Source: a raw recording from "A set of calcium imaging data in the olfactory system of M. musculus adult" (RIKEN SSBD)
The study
Two-photon GCaMP imaging in living adult mice of olfactory sensory neurons and of mitral/tufted cell dendrites in olfactory bulb glomeruli, under controlled nasal airflow. Series vary airflow rate, odor, dilution, and periodic or continuous airflow.

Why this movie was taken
It is one trial of a concentration series with odor mixtures. The mouse is tracheotomized, with artificial sniffing, one cycle per 0.6 s (inferred). The indicator is GCaMP3, in mitral/tufted cells (dendrites in glomeruli, inferred). The odor is a mixture containing benzaldehyde, 1:900 (name and dilution inferred from the file label; proportions unknown). Both panels show the same 509 x 24 µm strip. Top: fluorescence, gray. Bottom: dF/F against the mean of 48-53 s; black no change, red +30%, yellow +80%, white +150% or more (clipped), blue -25%, cyan -50%. There are 207 frames, 0.106 s apart, each the mean of 3 scans, covering 48.0-69.8 s of a 73 s recording. Stimulus times are not recorded; onset near 55 s is inferred from sampled trials of the series. The dF/F is blurred (4 µm), detector offset is not subtracted, and motion and bleaching are not corrected. No structures are labelled.

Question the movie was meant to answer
Does mitral/tufted cell calcium change along the strip during this odor trial, and if so where, when, and with what relation to the sniff cycle?

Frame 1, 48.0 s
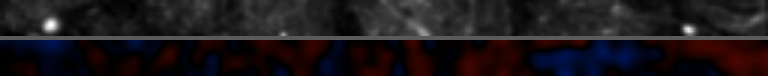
The strip probably crosses several olfactory bulb glomeruli, where mitral and tufted cells spread their apical dendritic tufts. Each glomerulus normally collects axons from sensory neurons expressing one odorant receptor. Those axons release glutamate onto the tufts, and calcium enters through glutamate receptors and voltage-gated channels, including when spikes backpropagate from the soma. GCaMP3 brightens as it binds that calcium, while periglomerular and short-axon cells shape the response through inhibition. Because the tracheotomy separates breathing from nasal flow, artificial sniffs every 0.6 s or so set when odor reaches the epithelium. The trial asks which tufts the benzaldehyde mixture recruits or suppresses, and whether they follow each sniff.

At 48.0 s, before the inferred odor onset, the dendrites are at rest or nearly so. Faint neuropil with fine processes, clearest mid-strip and near one end, is broken by darker gaps that may be glomerular borders. The few compact bright spots could be small somata or thick dendrites cut across; their resting brightness alone does not show that they are active. Relative to baseline, weak rises and dips are scattered along the strip, with one broader dip beside a mild rise. Spontaneous or sniff-driven activity, noise or slight tissue motion could each produce these, and one frame cannot separate them.

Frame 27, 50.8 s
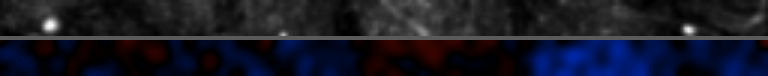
Mitral/tufted dendrites are already active before the inferred odor onset, in brief pulses of a few tenths of a second. In the neuropil between the mid-strip gap and the bright spot near one end, calcium starts below baseline, rises about 13% by 49.4 s, eases, rises about 11% again at 49.8-49.9 s and is back below baseline by 50.1-50.2 s. This patch is about 100 µm wide with a fairly sharp border, a plausible size for one glomerulus, whose tufts share sensory input and are coupled through dendrites. The mid-strip neuropil is low during most of these two pulses, so motion of the whole strip is an unlikely cause.

At 50.5 s the order reverses: the mid-strip tufts rise about 15% and a group across the gap about 10%, while the patch stays down. The mid-strip dips at 48.4, 49.1 and 49.7 s are also about 0.6 s apart, so a shared sniff-like drive may pace pulses of unequal size.

The patch's broad dip at 48.0 s now looks like a trough: its baseline averages peaks and troughs, so low values need not mean inhibition. Airflow-driven sensory input or spontaneous bursting could produce the pulses; their small size leaves slight tissue movement possible too.

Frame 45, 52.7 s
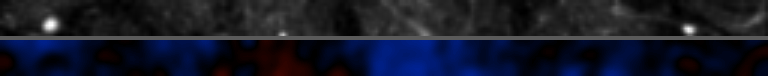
Mitral/tufted dendrites fluctuate at the expected sniff pace, still before the inferred odor onset. Mid-strip calcium rises near 51.2, 51.7 and, weakly, 52.3 s, with troughs between. Every one of its pulses since 48 s follows the last by about 0.6 s, which fits artificial sniffing, although no airflow record proves locking.

The two dendritic groups do not respond equally each time. The mid-strip tufts lead at 51.2 s, by about 12% against 7% in the previously active patch; at 51.7 s that patch reaches about 11% and the mid-strip only 5%. By 52.7 s the mid-strip is about 9% below baseline, probably a trough. Both groups thus pulse in the same cycles but with changing weight, which suggests glomerulus-specific gain on a shared rhythm. Even without odor, the airflow of each sniff is thought to drive sensory neurons, partly through mechanosensation (PMC7378796), and intrinsic bursting or inhibition could vary each glomerulus's gain. Pulses this small could still be partly slight axial motion.

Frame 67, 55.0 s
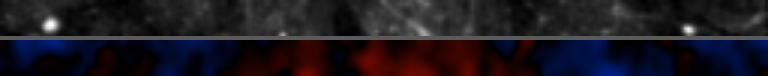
The mitral/tufted dendrites keep pulsing patch by patch, with no distinct odor response by 55.0 s, close to the inferred onset. After weak mid-strip rises at 53.0 and 53.5-53.6 s and low calcium across much of the strip at 53.8 s, the mid-strip tufts and the previously active patch rise together by about 10% at 54.1-54.2 s. At 54.6 s both have subsided, while neuropil across the mid-strip gap, last raised at 50.5 s, rises by 7-9% over about 120 µm. It spans a darker gap, so it may hold more than one glomerulus. At 54.7-54.8 s the mid-strip and patch rise again, so this side led them by about 0.1 s. At 55.0 s the mid-strip is up by about 7% but the patch is below baseline.

Unequal pulses and small timing differences are hard to explain by one motion of the whole strip, though local tissue movement remains possible. Differences in sensory drive, intrinsic bursting or inhibition between glomeruli could produce them. The 55.0 s rise is no larger than earlier ones, so it cannot be assigned to odor.

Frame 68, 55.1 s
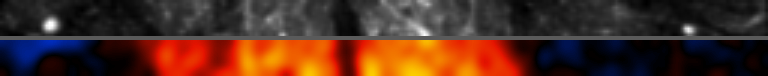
The mixture probably reaches the glomeruli now: mitral/tufted dendrites on both sides of the mid-strip gap take up calcium together, far more than in any earlier fluctuation. Within one 0.106 s frame, the mid-strip tufts and the nearer neuropil across the gap go from weakly raised to about 50% above baseline, and fine processes stand out. Such a steep start suggests synchronized sensory glutamate release, with dendritic spiking and coupling spreading calcium through each tuft.

Recruitment is selective. The previously active patch and the strip's far end stay near or below baseline, and the compact bright spots barely change, so a whole-strip focus shift is unlikely. The border with the silent patch is sharp, as between glomeruli receiving different receptor inputs. Across the gap, an outer portion rises less, by about 30%, perhaps a separate glomerulus. The mild 55.0 s mid-strip rise may have been the foot of this response. Sniff locking awaits later cycles.

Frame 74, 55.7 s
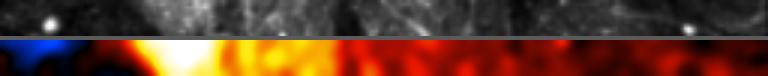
The mixture response splits into distinct glomerular time courses. Across the gap, the outer tufts, weakest at 55.1 s, keep gaining calcium until their core exceeds 150% (clipped) by about 55.6 s. Their inner neighbours peak near 75% at 55.2-55.3 s, dip to about 60% at 55.4 s and peak again, higher, near 83% at 55.6 s. This supports two separately driven glomeruli, and the outer one rises for longer and was not weaker, as the 55.1 s frame suggested. The mid-strip tufts are brief here: they peak at 55.2-55.3 s near 73%, then fall to roughly 22% by 55.7 s.

Because these fall while the outer tufts rise, whole-strip motion cannot explain the decay, so calcium signals can evidently drop this quickly here. Shorter sensory drive or periglomerular inhibition could end the mid-strip burst, while continuing glutamate release and recurrent excitation may sustain the outer one. The previously active patch rises only weakly, to about 18% near 55.4-55.5 s. The far end stays 5-7% below baseline throughout: no deeper than its earlier troughs but longer, so mild inhibition is possible, not proven. One cycle cannot establish sniff locking.

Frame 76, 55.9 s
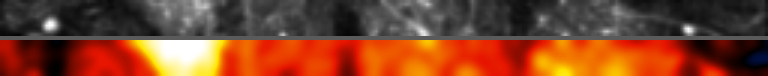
A second wave of calcium now enters the mitral/tufted dendrites, about 0.8 s after the first. That is longer than the 0.6 s sniff cycle, so the abrupt first burst probably fell off the regular rhythm, for example because odor switching disturbed the airflow or because the first burst was cut short and its next cycle suppressed. The mid-strip tufts climb again from about 23% to 45% between 55.8 and 55.9 s. The previously active patch starts at 55.8 s and overtakes them, going from about 12% to 50% with its border at the dark gap still sharp. Its weak first-cycle response therefore did not mean it was excluded; odor building up, or release from inhibition, could have recruited it late, but so could its own pre-odor bursting.

Glomerular phases differ: the inner tufts across the gap keep losing calcium, to about 40%, while the core of the outer tufts remains clipped above 150%, so little further change there can be read. The dim far end swings from below baseline to roughly +20%, although its bright spot stays unchanged. Shared sniff drive fits this broad rise, and slight motion may add to it, but the falling inner tufts argue against motion as the main cause. Two waves do not establish sniff locking.

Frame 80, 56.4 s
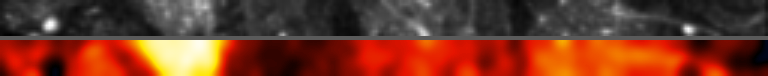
The second wave now ebbs, at different rates in different glomeruli. The inner tufts across the gap, which never joined it, keep losing calcium, from about 40% at 55.9 s to about 10% at 56.4 s, although their outer neighbours stay above 100%. Their sensory input has probably weakened, or periglomerular inhibition is holding them back; calcium clearance and GCaMP3 unbinding would then set the decline.

The mid-strip tufts peak near 50% at 56.0 s and then fall to roughly 30%, while the previously active patch peaks near 65% at 56.0-56.1 s and is still near 45%. It has thus become a strong, later participant. The outer tufts dip to about 120% at 56.0 s and return to about 130% at 56.2 s, so their plateau does carry a ripple, and its crest comes about 0.2 s after the mid-strip peak.

Far-end neuropil joins this wave strongly, reaching about 40% at 56.1 s and staying raised around its bright spot, which barely changes; this compact structure may be a soma with little calcium response. No third wave has begun by 56.4 s, so sniff locking remains unproven.

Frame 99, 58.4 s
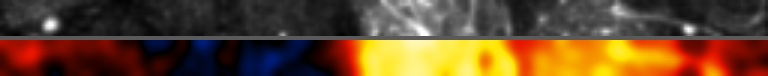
The odor response now changes hands between glomeruli. The outer tufts lose calcium in steps, from above 100% to about 73% at 56.7 s, back to 87% at 56.9 s, about 48% at 57.5 s and baseline by 58.4 s. Their plateau was therefore brief, and the mid-strip tufts, whose first burst was so short, become the strongest, going from about 30% to 75% by 56.7 s and roughly 97% at 58.4 s. The mixture's components may reach different receptors with different delays, or lateral inhibition and sensory adaptation may silence one glomerulus while input builds in another.

The mid-strip tufts and previously active patch pulse together: crests at 56.7, 57.2-57.3, 57.8 and 58.4 s, with clear troughs between. This spacing of just under 0.6 s strengthens the case for sniff-paced drive on a raised calcium level, still without an airflow record. The outer tufts crest about 0.2 s later in each cycle, at 56.9 and 57.5 s, so they follow a different phase, which whole-strip motion would not produce.

The inner tufts settle only about 3% below baseline from 57.1 s. This is too small to call suppression; lost tonic drive, weak inhibition, bleaching or slow drift could each explain it.

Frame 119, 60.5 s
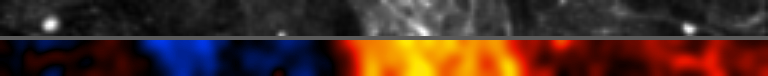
The glomeruli now settle into opposite states. The mid-strip tufts keep pulsing between about 65-75% and 90-98%, so their sensory input probably continues with each sniff. The previously active patch weakens from cycle to cycle, its crests falling from about 64% at 58.4 s to 30% at 60.2 s, and it is near 11% at 60.5 s. Adaptation of the sensory neurons, as seen after prolonged odor in other work (PMC4585128), or growing inhibition could cause that decline.

Both groups crest together near 59.0, 59.6 and 60.2 s, with troughs near 58.7, 59.3, 59.9 and 60.5 s, which fits a shared sniff rhythm. The 60.5 s drop is therefore the next trough and need not be the end of the odor.

The outer tufts, once clipped above 150%, pass their inner neighbours and fall to about 15% below baseline, while the inner ones stay only about 5% below. The far end remains near baseline, so uniform bleaching or drift explains this poorly. Loss of tonic sensory input, lateral inhibition from the active glomeruli or post-burst hyperpolarization could lower the outer calcium. In glutamate imaging elsewhere, suppressed mitral/tufted calcium nearly always came with suppressed glutamate input (PMC8059884), which favors reduced input, though this movie cannot distinguish them.

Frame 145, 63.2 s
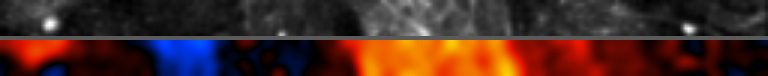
The mid-strip mitral/tufted tufts are still strongly active, but their drive steps down near 62 s. Their crests are about 84% at 60.8 s and 91% at 61.3 s, so the 60.5 s dip was a trough and not the end of the response. They then crest at only 75% at 61.9 s and 60% at 62.5 s, with troughs sinking from 64% at 61.7 s to 35% at 62.8 s, and reach about 59% at 63.1 s. Mean calcium over a cycle thus falls from near 75% to near 50% within about a second. Odor ending is a good candidate: in the same mouse's valeraldehyde-mixture trial, the driven tufts collapse from about 61.2 s. Adaptation or inhibition could also lower the drive. The previously active patch follows weakly, from about 29% to near baseline.

Far-end neuropil begins to pulse beside its bright spot at 61.3 s, as it also does in that other trial, locally reaching about 40% at 62.0 s. A drift of about 1 µm there accounts for only part of it, so late sensory input or disinhibition is possible.

The outer tufts stay 15-20% below baseline, while their inner neighbours, at most about 8% below, return to baseline at 63.2 s. The deeper suppression is glomerulus-specific.

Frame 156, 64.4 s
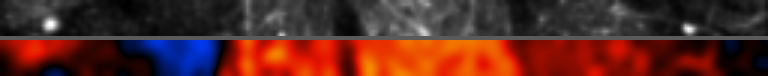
The inner tufts across the gap leave their slightly low state and start pulsing again, while the mid-strip tufts keep weakening. Inner-tuft calcium, near baseline at 63.2-63.7 s, rises about 12% at 63.9 s, falls back by 64.2 s, then jumps to about 34% at 64.4 s. Their outer neighbours stay 15-20% below baseline across a sharp border, so this is glomerulus-specific recovery rather than a focus shift. Fading inhibition from the weakening mid-strip glomerulus, recovered sensory input or intrinsic rebound bursting could drive it; odor offset is possible but unrecorded.

The mid-strip tufts crest near 56% at 63.7 s and 50% at 64.3 s, with troughs of about 30% near 63.5 and 64.1 s, and the previously active patch swings weakly with them. This 0.6 s spacing again supports sniff-paced drive. The inner tufts' two rises lag the mid-strip crests by 0.1-0.2 s, possibly a different sniff phase, though two cycles are weak evidence.

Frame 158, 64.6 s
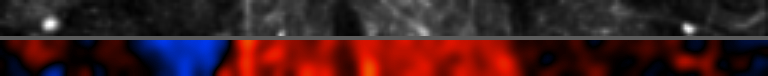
The active glomeruli now ebb, as expected between sniffs. From 64.4 to 64.6 s, calcium in the mid-strip tufts falls from about 44% to 24%, the previously active patch drops from roughly 18% to near baseline, and the far end loses most of its rise. After troughs near 63.5 and 64.1 s, this low point fits a cycle of about 0.6 s. Reduced glutamate release between sniffs, plus calcium clearance, probably drives the fall.

The inner tufts across the gap decline in the same interval, from about 34% to 23%, but stay well above the baseline level they showed at 64.2 s. Falling together does not mean falling in phase: the mid-strip had already crested at 64.3 s and is close to its trough, while the inner tufts crested about 0.1 s later and are only partway down. The outer tufts remain about 17% below baseline throughout, so they are still suppressed or lacking input. That selectivity argues against a uniform focus shift, though slight motion could add to the shared decline.

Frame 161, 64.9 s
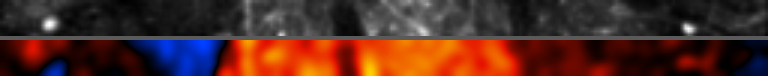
A new wave now enters the two active glomeruli, and they start it at different times. The mid-strip tufts reach their trough near 24% at 64.6 s, then climb to about 42% at 64.8 s and 46% at 64.9 s. That trough follows those near 63.5 and 64.1 s at roughly 0.6 s spacing, further supporting sniff-paced drive.

The inner tufts across the gap are still at about 15% through 64.8 s, then jump to roughly 43% within one frame. Their delay of about 0.1 s matches the previous two cycles, though one frame is the limit of resolution. Later receptor activation, or brief inhibition released into a synchronized dendritic burst, could explain the late, steep rise.

The outer tufts stay about 17% below baseline and the previously active patch rises only slightly, so recruitment remains glomerulus-specific and a uniform focus shift is unlikely.

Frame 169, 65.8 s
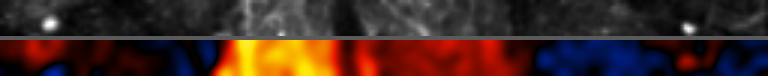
The inner tufts across the gap now become the strongest responders, while the mid-strip tufts fade. Inner-tuft calcium peaks near 56% at 65.0 s, falls to about 27% by 65.4 s, then jumps from 37% at 65.5 s to about 80% at 65.7 s. The mid-strip tufts peak earlier in both cycles, at 64.9 and 65.5 s, and already fall during that jump, to about 19% at 65.8 s. Both groups thus repeat at roughly 0.6 s, and the inner lag of 0.1-0.2 s holds over two more cycles. Delays of this size between glomeruli are known: odor-evoked calcium onsets in juxtaglomerular cells spread over about 150 ms, mostly according to glomerulus (PMC6397951). Slower receptor activation, or release from inhibition followed by a synchronized dendritic burst, could set it here.

The outer tufts, below baseline since about 58.5 s, lift from about 15% below to near baseline during the burst. Fading inhibition or returning input is plausible, and odor offset could cause either; out-of-focus light from their neighbours may add, since the lift coincides with the inner jump. The previously active patch pulses weakly with the mid-strip tufts and ends below baseline.

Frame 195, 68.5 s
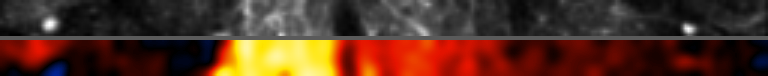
The inner tufts now carry the strongest response, and their outer neighbours begin to pulse again. Inner-tuft calcium crests once per 0.6 s cycle, near 94% at 66.2-66.3 s, 106% at 66.8 s, 119% at 67.5 s and 121% at 68.1 s, and its troughs climb too, from about 41% to 68%. So the 65.7 s burst began a growing rise with strong sniff-like modulation; late sensory input or released inhibition could drive it, possibly after odor offset.

The outer tufts join cycle by cycle, cresting about 9% above baseline at 66.3-66.4 s, 18% at 66.9 s and 21-22% at 67.6 and 68.1 s, with a return to about baseline or just below between crests. They crest about 0.1 s after the inner tufts, so leaked light from their neighbours explains this incompletely, and recovery from suppression is likelier.

The mid-strip tufts crest at 66.7, 67.3, 67.9 and 68.5 s, near 30-37%, each time 0.1-0.2 s before the inner tufts, and are lowest while the inner tufts are high. The previously active patch swings weakly with the mid-strip. These offsets repeat in every cycle and fit different phases on one sniff rhythm.

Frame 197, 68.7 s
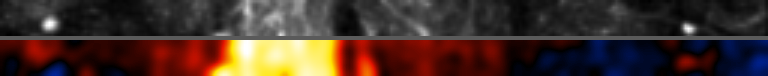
The glomeruli now move in opposite directions on the two sides of the mid-strip gap, as different phases on a shared sniff rhythm would produce. From 68.5 to 68.7 s, calcium in the inner tufts climbs from about 100% to 122% within the first 0.1 s and then eases to about 116%. Their outer neighbours rise from baseline to about 17%, still climbing when the inner tufts have crested. Meanwhile the mid-strip tufts fall from about 29% to 13%, and the previously active patch drops from about 8% above baseline to slightly below.

This repeats the 68.1 s pattern about 0.6 s later. Later receptor activation or inhibition released later in each cycle could delay the inner and outer tufts, while the mid-strip tufts lose calcium as their sensory input ebbs. Opposite changes exclude a uniform focus shift, though slight tissue tilt remains possible. The outer tufts' renewed rise supports their recovery from suppression.

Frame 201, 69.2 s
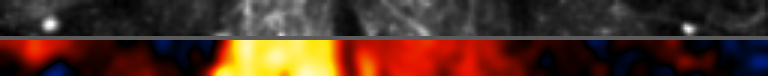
The mid-strip and inner tufts now pass through most of another cycle with their order preserved, the inner ones following. Mid-strip calcium bottoms near 10% at 68.8 s, is rising by 69.0 s and reaches about 27% at 69.1-69.2 s. Across the gap, inner-tuft calcium is still falling while the mid-strip recovers, from roughly 116% at 68.7 s to 70-73% at 69.0-69.1 s, and turns up only at 69.2 s, to about 103%. That delay of about 0.2 s matches earlier cycles and supports distinct phases on one sniff-paced drive, probably from later receptor input or later release from inhibition.

The inner tufts never return to baseline, so their tonic drive persists or calcium clears incompletely between sniffs. The outer tufts sink from about 17% to baseline by 69.1 s, so their recovery so far consists of brief pulses. The previously active patch climbs weakly, from about 5% below baseline to near baseline, again alongside the mid-strip tufts.

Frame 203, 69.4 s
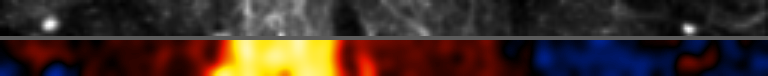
The mid-strip tufts have passed this cycle's peak and lose calcium while the inner tufts across the gap are still high, so the two glomeruli keep their offset. Mid-strip calcium drops from about 27% at 69.2 s to 19% at 69.3 s and 11% at 69.4 s, probably because glutamate release ebbs between sniffs. The previously active patch falls alongside, from near baseline to about 7% below, and the far end also subsides.

The inner tufts climb from about 103% to 116% at 69.3 s and are back near 102% at 69.4 s. Their crest comes about 0.6 s after the last one and 0.1-0.2 s after the mid-strip peak. The outer tufts rise from baseline to 10-12%, again close to the inner tufts' phase. Late receptor input or release from inhibition remains plausible for both. A 0.2 s fall is near the limit for GCaMP3, whose fluorescence decays in roughly 0.2-0.25 s in beating heart cells (PMC4630588), so the indicator probably smooths the calcium swings seen here, and true troughs may be deeper.

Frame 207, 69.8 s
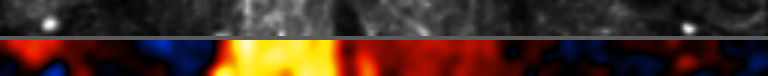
The mid-strip and inner tufts complete one more ordered cycle as the movie ends. Mid-strip calcium stays near 11% through 69.5 s, peaks at about 23% at 69.7 s and is already easing at 69.8 s. The inner tufts across the gap fall from about 100% to 60% at 69.6 s, while the mid-strip rises, then regain about 92%. Both troughs come roughly 0.6 s after the previous ones, with the inner lag still 0.1-0.2 s. The previously active patch swings weakly with the mid-strip. Far-end neuropil also pulses, locally to about 30%, right beside its bright spot; that spot has drifted by about 1 µm, so only part of this rise may be calcium. The outer tufts slip about 6% below baseline, so their recovery remains intermittent.

Across the trial, the outer, mid-strip and inner tufts all began rising together at 55.1 s but dominated in turn: outer, then mid-strip, and finally inner. Receptor kinetics, adaptation, lateral inhibition and, for the inner tufts, odor ending could combine to produce this. Pulsing at the expected sniff interval strongly suggests sniff-paced drive, but without airflow or odor timing, neither absolute phase nor odor offset can be assigned.

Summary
Olfactory sensory neurons expressing one receptor normally converge on a glomerulus, where glutamate drives calcium into mitral/tufted tufts and local inhibition shapes the response. Before 55 s, the tufts here pulsed by up to about 15% at 0.6 s intervals, unequally from patch to patch, probably from airflow with intrinsic bursting. At 55.1 s, tufts on both sides of the mid-strip gap rose abruptly, probably as the mixture arrived. The core of the outer tufts exceeded 150% by about 55.6 s, then calcium there fell to baseline by 58.4 s and stayed 15-20% below it from about 60 to 65 s. The mid-strip tufts pulsed between about 65% and 95% through most of 58-61.5 s, stepped down near 62 s and then faded. The patch beyond them joined strongly near 55.8 s and weakened by 60.5 s. The inner tufts responded early, stayed slightly (3-8%) below baseline from about 57 to 63 s, restarted from 63.9 s and crested near 120% from 67.5 s. Differing receptor input, adaptation, lateral inhibition and odor ending could produce this relay, but the movie cannot separate them.

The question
The movie answers partly. Calcium clearly changes, and in glomerulus-sized domains: the outer tufts dominate at 55.7 s, the mid-strip tufts at 58-63 s (with the outer ones suppressed), and the inner tufts from 65.7 s. Neighbours changing in opposite directions argue against whole-strip motion. The relation to sniffing is strong but indirect: mid-strip crests recur every 0.59-0.60 s throughout, before and during the presumed odor, the exception being the first 55.2 s burst, which precedes the next crest by 0.8 s. Patch and mid-strip pulse together, while outer and inner tufts crest later in the cycle. Without airflow or odor records, absolute sniff phase, response latency and odor offset cannot be assigned. In the same mouse's valeraldehyde-mixture trial the driven tufts collapse from about 61.2 s, so odor may have ended near 61-62 s here too. One trial also cannot show concentration dependence.

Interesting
1. The inner tufts switch from a slightly low state to their strongest response as the mid-strip tufts fade, probably after the odor has ended. This could mean an odor-off response, late receptor input or released lateral inhibition. The switch is clear; its cause is not. In the valeraldehyde-mixture trial these tufts are instead driven early and then suppressed, so the late rise depends on the stimulus. Recorded odor timing, imaging of sensory axon terminals and local GABA-receptor block would distinguish the causes.

2. From 63.9 s the inner tufts lag the mid-strip tufts by 0.1-0.2 s in every cycle, and the outer tufts lag the inner by about another 0.1 s. Slower receptor activation or rhythmic inhibition could set this phase. Before odor, the inner tufts' weak pulses led the mid-strip by a similar amount, so the order is probably not a fixed property of these glomeruli, though slight motion could affect pulses that small. Confidence in the late lag is high; in its cause, low. Faster imaging with recorded airflow, and changed sniff rates, would show whether the delay or the phase is fixed.

3. Before the presumed odor, neighbouring patches follow one 0.6 s rhythm but with different weight in each cycle. Mechanosensory drive with local bursting or inhibition could set each glomerulus's gain. Confidence is low to moderate, because the pulses are small and motion is uncorrected. Stopping airflow, with a calcium-insensitive reference dye, would test it.

